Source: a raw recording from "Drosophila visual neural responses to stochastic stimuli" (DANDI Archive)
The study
The authors alter ion channel expression in single cell types of the fly motion-detection circuit, and ask how the timing of excitatory and inhibitory inputs sets the speed tuning of motion detection. T4 cells (light edges) receive excitation from Mi1 and Tm3 and inhibition from Mi4 and CT1.

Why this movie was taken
It is one recording of many, made to measure input-neuron activity with altered channels and in controls. Here a living female Drosophila expresses the bacterial sodium channel NaChBac in Mi1. Two-photon imaging (930 nm) of Mi1 axons in the optic lobe; GCaMP6f brightens as calcium rises. One grayscale fluorescence panel. The clip runs 0 to 59.69 s (195 frames, about 0.31 s apart), an excerpt of raw frames 7241-8020 of 11577, 4 averaged per frame, with 1 px smoothing, fixed contrast and 2x enlargement. Times assume 13 Hz; the series header says 3 Hz, taken as an error. Visual stimuli were used in the session, but what was shown during this clip, and when, is not stored. Stripes or uniform background flicker are probably stray stimulus light. Frames appear already motion-corrected, so jumps or black margins may occur. Scale and orientation are unknown.

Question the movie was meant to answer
Does calcium in the Mi1 axons change over time in this fly, and if so where, when and how fast?

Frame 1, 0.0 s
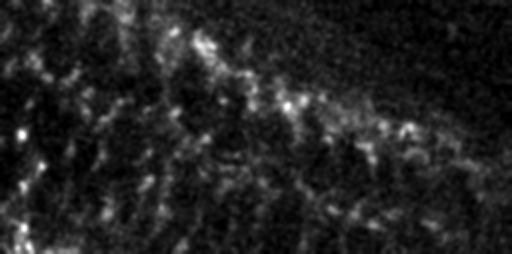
Mi1 neurons repeat across the medulla, about one per visual column, each carrying the signal from one point in the fly's view. From other work, light excites them by sign inversion: photoreceptors inhibit L1 when light rises, L1 then releases less inhibitory glutamate, and Mi1 depolarizes. Calcium enters its axon terminal, and the acetylcholine it releases excites T4 dendrites in medulla layer 10. Mi1 signals mainly with graded voltage changes. NaChBac, a voltage-gated sodium channel that inactivates slowly, should amplify and probably prolong depolarizations, and could even make them regenerative. The experiment asks how that reshapes the timing of T4's excitatory input.

At this moment GCaMP6f fluorescence is strongest in a chain of patches along one border of the neuropil, beyond which lies nearly dark tissue. The close-up resolves bright varicosities within that band, with short processes running inward from some. This band is probably a layer of Mi1 terminals, perhaps layer 10, and the sparser spots and strands deeper in are probably other arbors and connecting neurites. The terminals differ in brightness, but one frame cannot separate higher calcium from more indicator or better focus, so it gives a starting level and not yet a response.

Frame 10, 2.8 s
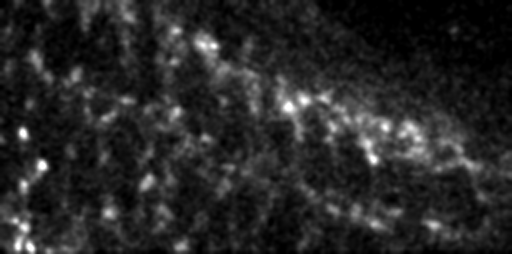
Mi1 axons in one part of the field probably take up calcium at the end of this interval. A first, weaker rise at 0.3 s is shared by terminals in the far stretch, the middle of the band and deeper in, and is mostly gone by 0.6 s. The terminals then flicker until 2.5 s, some of the deeper ones slowly losing signal. Within the next 0.3 s the varicosities along the far stretch of the border band brighten together, the tip of one inward process by about half, and so do the spots in the fainter, parallel row deeper in. The band's brightest cluster at the other end barely changes.

A rise shared by neighbouring terminals at two depths, but not by the whole field, fits depolarization of a group of adjacent columns, perhaps as light increases over one region of the fly's view. NaChBac could be enlarging it, but without a control or the stimulus record that is a guess. Stray light is a poor explanation, because the tissue outside the neuropil dims in the same step. A slight focus shift could still contribute, so whether the rise persists matters.

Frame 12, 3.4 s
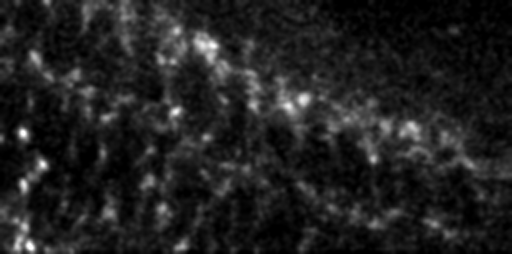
The Mi1 axons of the far stretch that took up calcium at 2.8 s are now clearing it, and their rise proves brief. By 3.1 s most varicosities there have dimmed, including the inward-pointing process that had been among the brightest, and the deeper parallel row fades with them. The decline to 3.4 s is smaller and uneven, while the brightest cluster at the band's other end stays high. Not all terminals follow: one deeper varicosity below the middle of the band keeps gaining, so different columns are driven at different moments.

In the far stretch the same terminals rose and fell together at both depths, which fits a short depolarization of neighbouring columns followed by calcium extrusion and buffering. GCaMP6f's own decay and the 0.3 s averaging blur the true speed. NaChBac inactivates 10 to 100 times more slowly than eukaryotic sodium channels and often gives plateaus longer than 100 ms [PMC12487611], so a brief regenerative event remains possible, but these terminals show no depolarization sustained for seconds. Some fine processes also change outline, so a passing focus shift could still contribute.

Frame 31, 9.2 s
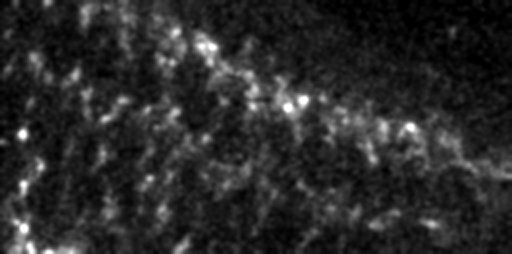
Mi1 axons fall together to a low, steady calcium level by about 5 s and rise together again at 9.2 s, probably because one visual stimulus period ends and another begins. In the middle of the border band and deeper in, varicosities lose roughly a quarter to a half of their signal between 4.0 and 5.2 s and stay low for about four seconds. At 9.2 s they recover within a single 0.3 s step, some nearly doubling. Stray light in the tissue outside the neuropil supports this timing: it flickers strongly at first, holds steady through the quiet seconds, and brightens again at 9.2 s, though far less than the terminals do.

The far stretch does the opposite. As the others fall, its bright pair of varicosities gains about a third and the neurite at the band's end roughly doubles. Those columns may be released from surround inhibition when the stimulus stops. A tilt of the imaged plane could also produce opposite changes, so whether they repeat with the stimulus matters. NaChBac could sharpen the 9.2 s upstroke, but that is a guess.

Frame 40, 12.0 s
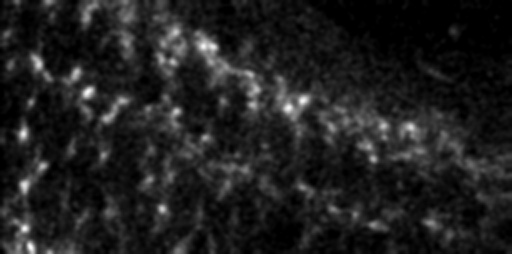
Mi1 axons in the middle of the field and deeper in keep the raised calcium they gained at 9.2 s, while the far stretch of the border band loses signal. By 10.8 s its brightest varicosity is down by about 40% and the neurite at the band's end by half, a slower change than the rise that preceded it. The tissue outside the neuropil flickers throughout, so a visual stimulus is probably running. Light over one part of the fly's view could be exciting some columns and, through feedback or surround inhibition, lowering calcium in others.

Within this raised state single terminals still fluctuate. One varicosity in the deeper row is bright at 9.8 s, falls to its low level by 10.8 s, then climbs to become the brightest of its group at 12.0 s, about three times its low point, with neighbours following more weakly. Such local rises fit graded depolarization in one or a few columns; NaChBac may enlarge them, but one fluctuation cannot show that. The thin process seen beyond the border at 12.0 s appears when the flickering haze is lowest, so it does not by itself mean that the tissue moved.

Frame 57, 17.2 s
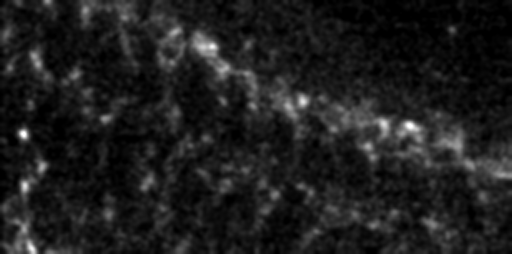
Mi1 axons lose their raised calcium together at about 14.5 to 15.1 s, probably because the stimulus ends. Until then the middle of the border band and the deeper terminals stay high and fluctuate; the deeper varicosity that peaked at 12.0 s drops by nearly half within 0.3 s. Then they fall across the field, several deeper varicosities losing about half their signal in two or three steps, and they stay dim through 17.2 s. The flicker of stray light outside the neuropil stops at the same time.

The far stretch again changes the other way. One of its bright varicosities begins to recover by 13.2 s, its partner follows at 15.4 s, and the neurite at the band's end climbs steadily to more than twice its earlier level. This repeats the exchange that followed the first quiet transition near 4.5 s, which favours two groups of columns with opposite calcium responses over chance drift. Stimulus-locked tissue movement could still contribute. Terminals that were held up for about five seconds returned to their low level within about a second, so nothing here points to NaChBac keeping them depolarized after the drive stops.

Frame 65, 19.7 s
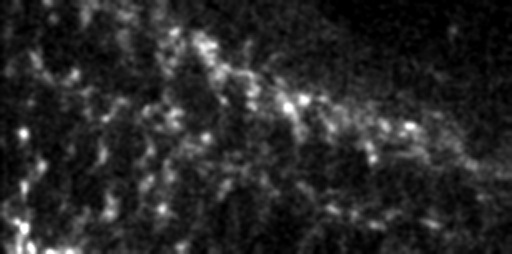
One Mi1 arbor on the border band probably undergoes a large, isolated calcium surge. Within 0.3 s, at 17.5 s, its signal rises to at least 2.7 times its earlier level, lighting a varicosity and a short side branch in place. It stays near the limit of the display until about 18.2 s, fades through 18.5 and 18.8 s, and is close to its starting level by 19.1 s. Most neighbours barely change. The surge comes in the quiet period, when the stray flicker is off and other responding terminals are low, so it is probably not driven by the stimulus. A regenerative event sustained by NaChBac's slow inactivation would fit, but so would spontaneous activity, and a structure moving into the plane is not fully excluded.

At 19.4 to 19.7 s, varicosities in the middle of the band and deeper in rise together, some doubling within 0.6 s. This repeats the 9.2 s onset about ten seconds later and fits shared visual drive returning to many columns. The far-end neurite, which had begun to fade by 18.5 s, is low again. Sharper varicosities are expected when their calcium rises, so refocusing need not be invoked.

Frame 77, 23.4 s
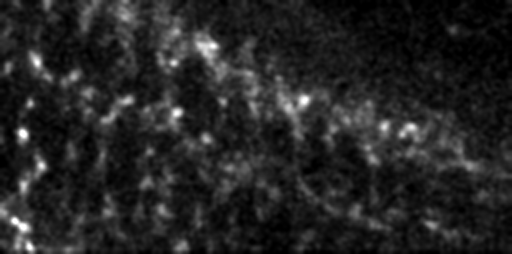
The Mi1 axons settle from the sharp onset at 19.7 s to a raised, fluctuating calcium level that lasts through 23.4 s. The peak sags within about 0.6 s, most clearly in the isolated deeper varicosities, which lose about 40% but stay far above their level of the quiet seconds before. In other flies Mi1 answers light onset with a transient followed by a sustained plateau [PMC13211874], and these terminals resemble that, so the plateau alone does not indicate NaChBac.

Further shared rises are superimposed. Between 21.5 and 22.5 s the hooked arbor's neighbourhood, the far stretch's inward bead and several deeper varicosities brighten again, and one deeper varicosity is as bright at 23.4 s as at any point since the onset. Columns are therefore probably being driven repeatedly rather than once. The far-end neurite stays low the whole time, as it did in the earlier active period from 10 to 14 s. Fine processes also come and go, including one that links the border band with the deeper row at 23.4 s; small movements may bring them into the plane, and this one suggests that some arbors in the two rows belong to the same axons.

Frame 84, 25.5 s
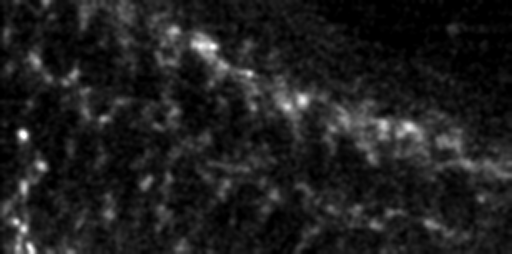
Mi1 axons in the middle of the field lose their raised calcium together at about 24.3 to 24.6 s, as they did at about 14.5 s, so a stimulus period has probably ended. The brightest deeper varicosity halves in a single 0.3 s step, the isolated deeper spots fall over about half a second, and parts of the border band, including the hooked arbor, dim with them. The loss is therefore not confined to one depth, as expected if graded voltage spreads along each short Mi1 axon.

The far stretch again moves the opposite way but more slowly: its bright pair gains from 24.3 s, and the far-end neurite climbs steadily, nearly doubling by 25.5 s. An isolated bright varicosity near the far edge of the deeper neuropil keeps its level, so the whole image has not dimmed. Two groups of columns with opposite responses to the same stimulus explain this, the third such ending. Some fine strands also change outline, so slight movement may add to it. Calcium clears within about a second of the drive ending, with no sign that NaChBac prolongs the depolarization.

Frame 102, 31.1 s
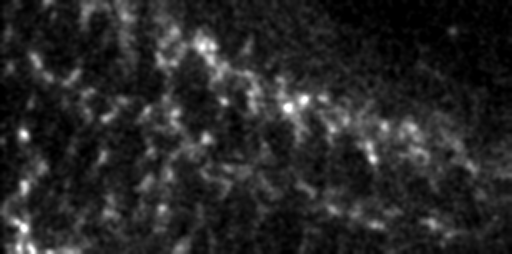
Mi1 axons begin another shared calcium response near 29.2 s, about ten seconds after the last onset, so it is probably driven by the same repeating stimulus. Until 28.9 s the middle and deeper terminals stay low and steady. From 29.2 s the deeper varicosities rise first. The hooked arbor and the varicosities along the band follow over the next two seconds, and many reach a peak at 31.1 s, when two isolated deeper spots are about twice their quiet level. The onset builds more gradually than those at 9.2 and 19.7 s, perhaps because light reached these columns in a different sequence.

The bright pair in the far stretch fades over the same seconds and the far-end neurite loses about half its signal, for the third time together with a rise elsewhere. Such regular timing is hard to reconcile with random tissue drift. It fits excitation of some columns and suppression of others, perhaps by wide-field inhibitory feedback; in other flies the GABAergic cell C2 reduces Mi1's response [PMC13211874]. Movement evoked by the stimulus remains possible. The gradual build-up is no evidence of a NaChBac-driven upstroke.

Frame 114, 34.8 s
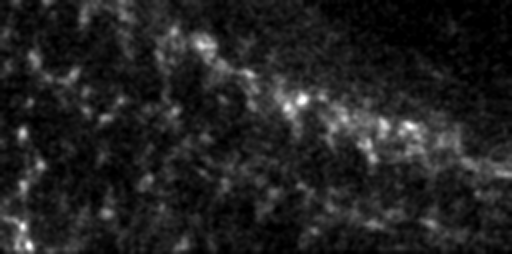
Mi1 axons hold raised, fluctuating calcium until about 34.2 s and then drop back, probably as another stimulus period ends. During the raised phase several brief shared rises stand out. At 32.0 s the inward process of the far stretch peaks. At 32.9 s it brightens again with other band varicosities and a deeper varicosity near the middle, and all have fallen by 33.5 s. These are probably short depolarizations riding on the sustained response.

The end is not simultaneous everywhere. At 34.5 s the deeper varicosities are already falling, while the varicosities of the far half of the band, including the inward process, flare once more and then dim by 34.8 to 35.1 s. Neighbouring columns therefore lose their drive at slightly different times, as would happen if a moving or patterned stimulus left different points of the view in sequence. The far-end neurite and the bright pair recover from 34.5 s, the same order as at earlier endings. Opposite calcium responses explain the exchange better than a return of the tissue, though movement may add to it. Each rise lasts well under a second, so nothing shows NaChBac prolonging it.

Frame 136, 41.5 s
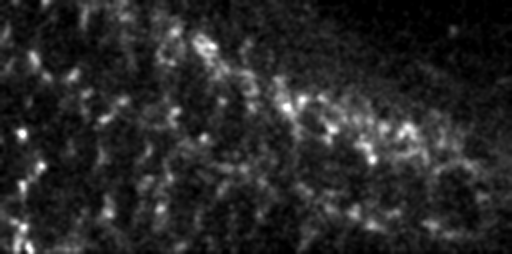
Mi1 axons start a new shared response at about 39.1 to 39.7 s, and those in the far half of the border band add a sharper calcium rise at 41.5 s. From 35 to 38.8 s the terminals stay at their low quiet level. The deeper varicosities then climb over about a second as stray flicker outside the neuropil returns, some doubling by 39.7 s, and the far-end neurite loses more than half its signal by 40.0 s. This is the fourth onset seen, again about ten seconds after the last, so the visual stimulus has probably resumed.

The 41.5 s event differs. Within about 0.3 s the inward two-bead process and its neighbours on the band rise by roughly half or more, and spots in the deeper row gain too, while the process largely keeps its outline. This resembles 2.8 s in the same terminals, and favours shared depolarization of neighbouring columns when light changes over their part of the view. The outside haze rises only slightly and cannot account for it. A small focus change may contribute, and any NaChBac effect remains a guess.

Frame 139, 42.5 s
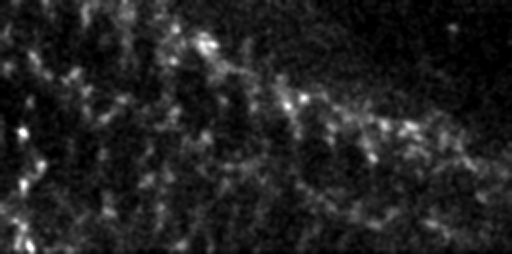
The Mi1 axons in the far stretch of the border band finish a shared depolarization and then probably clear their calcium. The tip of the inward two-bead process and the cluster beside it are brightest at 41.8 s, then fade in steps through 42.2 and 42.5 s. Varicosities in the deeper row weaken over the same 0.7 s, and one deeper varicosity near the middle of the band also falls, while the brightest cluster at the band's other end changes little.

The decay favours calcium: the tip bead and the neighbouring cluster dim in place with roughly the same outlines, and both rows fall together, as after 2.8 s. The middle and deeper terminals stay above the level they had before 39 s, so this is one pulse within a continuing response and not its end. The far-end neurite recovers somewhat as the far stretch dims, perhaps because the strongest inhibition has passed; slight movement could also contribute. The decay lasts under a second, giving no sign of a prolonged NaChBac-driven plateau.

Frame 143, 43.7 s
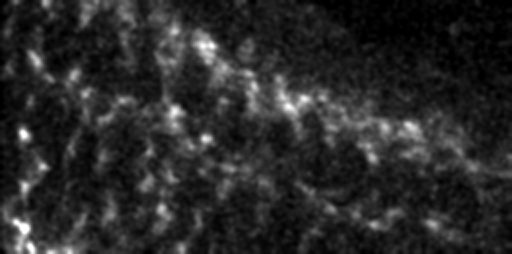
Mi1 axons in the middle of the border band and in the deeper rows probably gain calcium together twice in this interval, at 42.8 and again at 43.7 s. At 42.8 s a deeper varicosity near the middle of the band doubles within 0.3 s, the hook's inward limb brightens with it, and isolated deeper spots gain more weakly. They sag by 43.4 s, then rise together once more, the deeper spots by about half or more. The two-bead process of the far stretch, which led at 41.8 s, does not rise in either event.

Different columns are therefore active at different moments within the same response, as expected if light reaches different points of the fly's view in turn. The far-end neurite stays low, so the stimulus is probably still on. Thin neurites also become visible at 43.7 s, one running through the deeper neuropil and another joining the border band to a deeper varicosity; calcium could make such faint processes visible, though some refocusing may help. The 0.9 s between the two rises shows that these terminals can fall and recover quickly, but it cannot show whether NaChBac shaped them.

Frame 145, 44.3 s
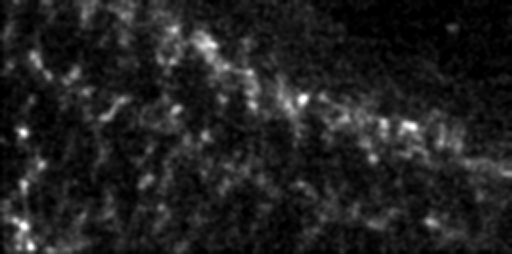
The Mi1 axons lose the shared signal of 43.7 s by about 44.3 s, probably as another stimulus period ends. The two brightest deeper varicosities near the middle of the band are still bright at 44.0 s, then lose nearly half their signal by 44.3 s, dimming in place as expected when calcium is cleared. Isolated deeper spots and many fainter arbors weaken too, and the hook's inward limb loses signal as it separates into beads.

The timing matches earlier endings, at about 14.5, 24.5 and 34.5 s, and so does the reverse change elsewhere: the far-end neurite begins to recover and the bright pair in the far stretch is strong at 44.0 to 44.3 s. A single stimulus ending, with calcium falling in driven columns and returning in suppressed ones, accounts for both. Thin neurites that appeared with the rise fade or break up; they may simply sink below detection as calcium falls, although a small shift of the imaged plane could contribute. The fast decay shows no NaChBac-driven plateau after the drive stops.

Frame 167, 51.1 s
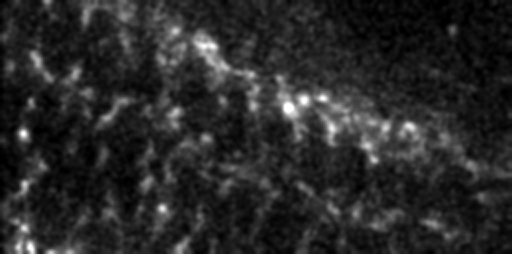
Mi1 axons stay at their quiet level until about 48.9 s, then respond again, and those in the far half of the border band reach a peak at 51.1 s. In the quiet seconds the bright pair of the far stretch and the far-end neurite are high; one of the pair dims between 46.8 and 47.4 s, well before the next onset. From 49.2 s isolated deeper spots and the deeper varicosity near the middle of the band climb, the neurite falls by about half, and stray flicker outside the neuropil returns by 49.8 s. This onset comes about ten seconds after the last one, so it is probably driven by the visual stimulus.

Between 49.8 and 51.1 s varicosities along the far half of the band join, the strongest more than doubling, and the inward processes beside them gain less. The former bright pair does not recover. Graded calcium entry into a group of neighbouring columns fits. Haze just beyond the border also rises and adds light to this peak, but by only a small part of what the terminals gain. Any NaChBac effect remains untestable here.

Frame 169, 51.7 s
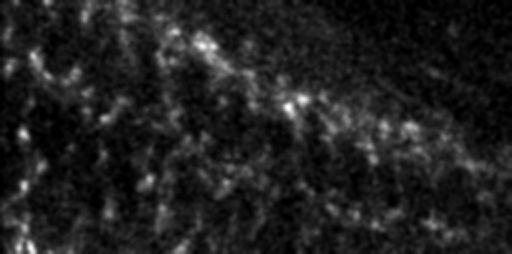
The Mi1 axons lose most of their raised calcium within about 0.6 s, and the loss extends well beyond the far half of the border band. Varicosities there fall by about half from 51.1 s; the two-bead process is still crisp at 51.4 s and then dims in place. Deeper varicosities near the middle of the band also drop, some to nearly their quiet level. The brightest cluster at the band's other end holds, so the image has not uniformly darkened.

This dip differs from the end of a stimulus period. When earlier responses ended, the far-end neurite and the bright pair brightened; here they stay low or fall further, and stray flicker continues outside the neuropil. If a tilt of the imaged plane caused the exchange between regions, the neurite should have returned as the others faded. A brief loss of excitatory drive during a continuing stimulus, perhaps a dark phase over these columns, therefore fits better. The haze beyond the border also falls, which explains only a small part of the loss. The terminals clear their calcium quickly, with no NaChBac-driven plateau.

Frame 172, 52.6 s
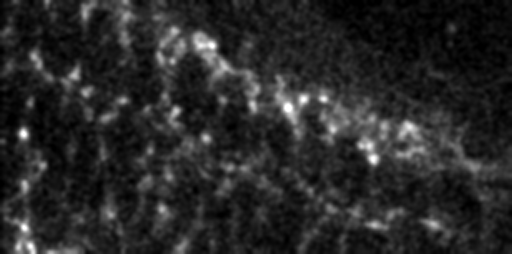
Mi1 axons gain calcium again by 52.6 s, probably as excitatory drive returns within the same stimulus period. After a low point near 51.7 to 52.0 s, an isolated deeper spot is already recovering at 52.3 s, and within the next 0.3 s many terminals follow. The tip of the inward two-bead process rises by more than half and becomes one of the brightest sites, with its upper bead resolving into a close pair. The third varicosity along the band reappears, and terminals in the middle of the band and deeper in strengthen.

A second depolarization of the same columns, about 1.5 s after the first, fits, since the tip bead brightens in place and the rise spans both depths. The far-end neurite stays low, so the field has not returned to its quiet state. The terminals and thin neurites also look sharper, and the outside haze rises, but brighter arbors would look sharper anyway and the haze is small beside the gain. The abrupt rise could suit NaChBac amplification, but ordinary Mi1 depolarization explains it equally well.

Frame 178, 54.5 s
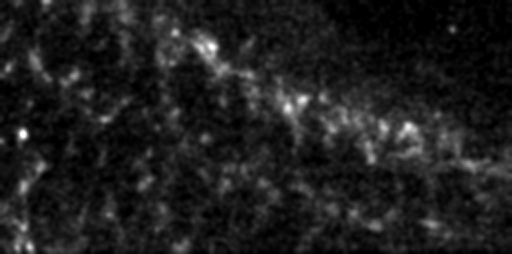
Mi1 axons dip, recover and then lose their raised calcium by about 54.5 s, when the stimulus period probably ends. The two-bead process is brightest at 52.6 to 52.9 s, drops by 53.2 s, partly recovers at 53.5 s and declines in steps after that. Deeper varicosities follow the same dip and rebound, then fall to their quiet level by 54.2 to 54.5 s. An isolated bright deeper spot far from the band holds, so the whole image has not darkened.

Terminals at both depths moving together within 0.3 s steps fits drive that switches repeatedly during the stimulus. A single calcium decay, or a NaChBac-driven plateau, would not dip and rebound like this. The far-end neurite stays low through the dip at 53.2 s and only begins to recover at 54.5 s, which separates a brief loss of drive from the true end of the response. The ending comes about ten seconds after the one at 44.3 s. Small changes in the upper beads' outline suggest that slight movement is superimposed.

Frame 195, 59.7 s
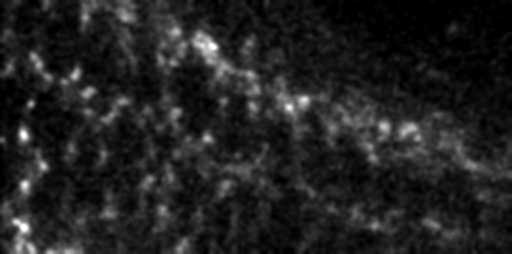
The Mi1 axons stay at their quiet level from about 55 s and begin another shared calcium response at 59.1 s, about ten seconds after the last. By 59.7 s beads in the deeper row and several isolated deeper spots have gained half as much again or more, along with parts of the middle border band. The bright pair in the far stretch and the far-end neurite lose signal over the same steps. The brightest isolated deeper varicosity holds steady, so this is not a change in overall brightness. The neurite had already sagged from 56 to 58 s, within the quiet period, so it does not follow the cycle exactly and movement may affect it.

The clip ends before this response can be followed. Overall, the Mi1 terminals alternate between about five seconds of raised, fluctuating calcium and about five quiet seconds, rising within a fraction of a second to two seconds and falling within about one. Control flies of the same study show the same ten-second cycle, so it reflects the stimulus schedule and not NaChBac. Without the stimulus record, the channel's effect on timing cannot be judged.

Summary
Mi1 neurons carry light-increment signals, column by column, to T4 dendrites; depolarization admits calcium into their terminals and drives acetylcholine release. In this movie the Mi1 arbors alternate every ten seconds between about five seconds of raised, fluctuating calcium and about five quiet seconds. Responses begin near 9.2, 19.4, 29.2, 39.3, 49.2 and 59.1 s and end near 4.5, 14.5, 24.5, 34.5, 44.5 and 54.5 s. Responding varicosities, in the middle of the border band, the inward processes and deeper in, average about 70% above their quiet level. Stray light flickers two to three times more strongly during the raised phases, and other flies of the study, controls included, show the same cycle, so it is almost certainly the visual stimulus schedule. The bright pair of the far stretch and the far-end neurite change the opposite way, losing about a third. Within responses, shorter pulses come and go, for example at 2.8, 41.5 to 41.8, 43.7, 51.1 and 52.6 s. One border arbor flared alone at 17.5 s, in a quiet phase.

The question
Yes, calcium in the Mi1 axons changes over time. Most responding terminals rise partly within 0.3 to 0.6 s of onset, reach full level within about two seconds and fall within about one second of the end. Movement is an unlikely main cause: several isolated varicosities nearly double in brightness without changing width or position, while a fibre and a spot outside the neuropil and one bright deep varicosity stay constant. Slight movement does occur, and it may add to the changes in fine neurites. NaChBac's effect cannot be judged. In other flies Mi1 also shows a transient and then a plateau during light [PMC13211874], and NaChBac can even reduce excitability, as in Kenyon cells [PMC12487611]. The two control recordings available move too much for a comparison of response shape.

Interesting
First, neighbouring parts of the arbor field respond with opposite sign. The suppressed group falls over about a second, more slowly than the others first rise, which suggests inhibition of columns beside the stimulated ones. Confidence in the pattern is high, in the cause moderate to low, because stimulus-locked tilt could mimic part of it. Mapping each terminal's receptive field with local spots, with a calcium-insensitive red marker, would test this.

Second, one arbor flared to at least 2.7 times its level at 17.5 s, while the stimulus was probably off, and was back near its starting level by 19.1 s. It could be a regenerative event enabled by NaChBac. Confidence that it is calcium is fairly high, in NaChBac low. Counting such events in darkness in NaChBac and control flies would test this.

Third, during responses the terminals form two groups, the far half of the band and the middle with the deeper spots, that vary more closely within each group than between them; in quiet periods this coupling mostly disappears. Different columns are probably driven in turn by a patterned stimulus. Confidence is moderate. Aligning the traces to the stimulus record would test this.

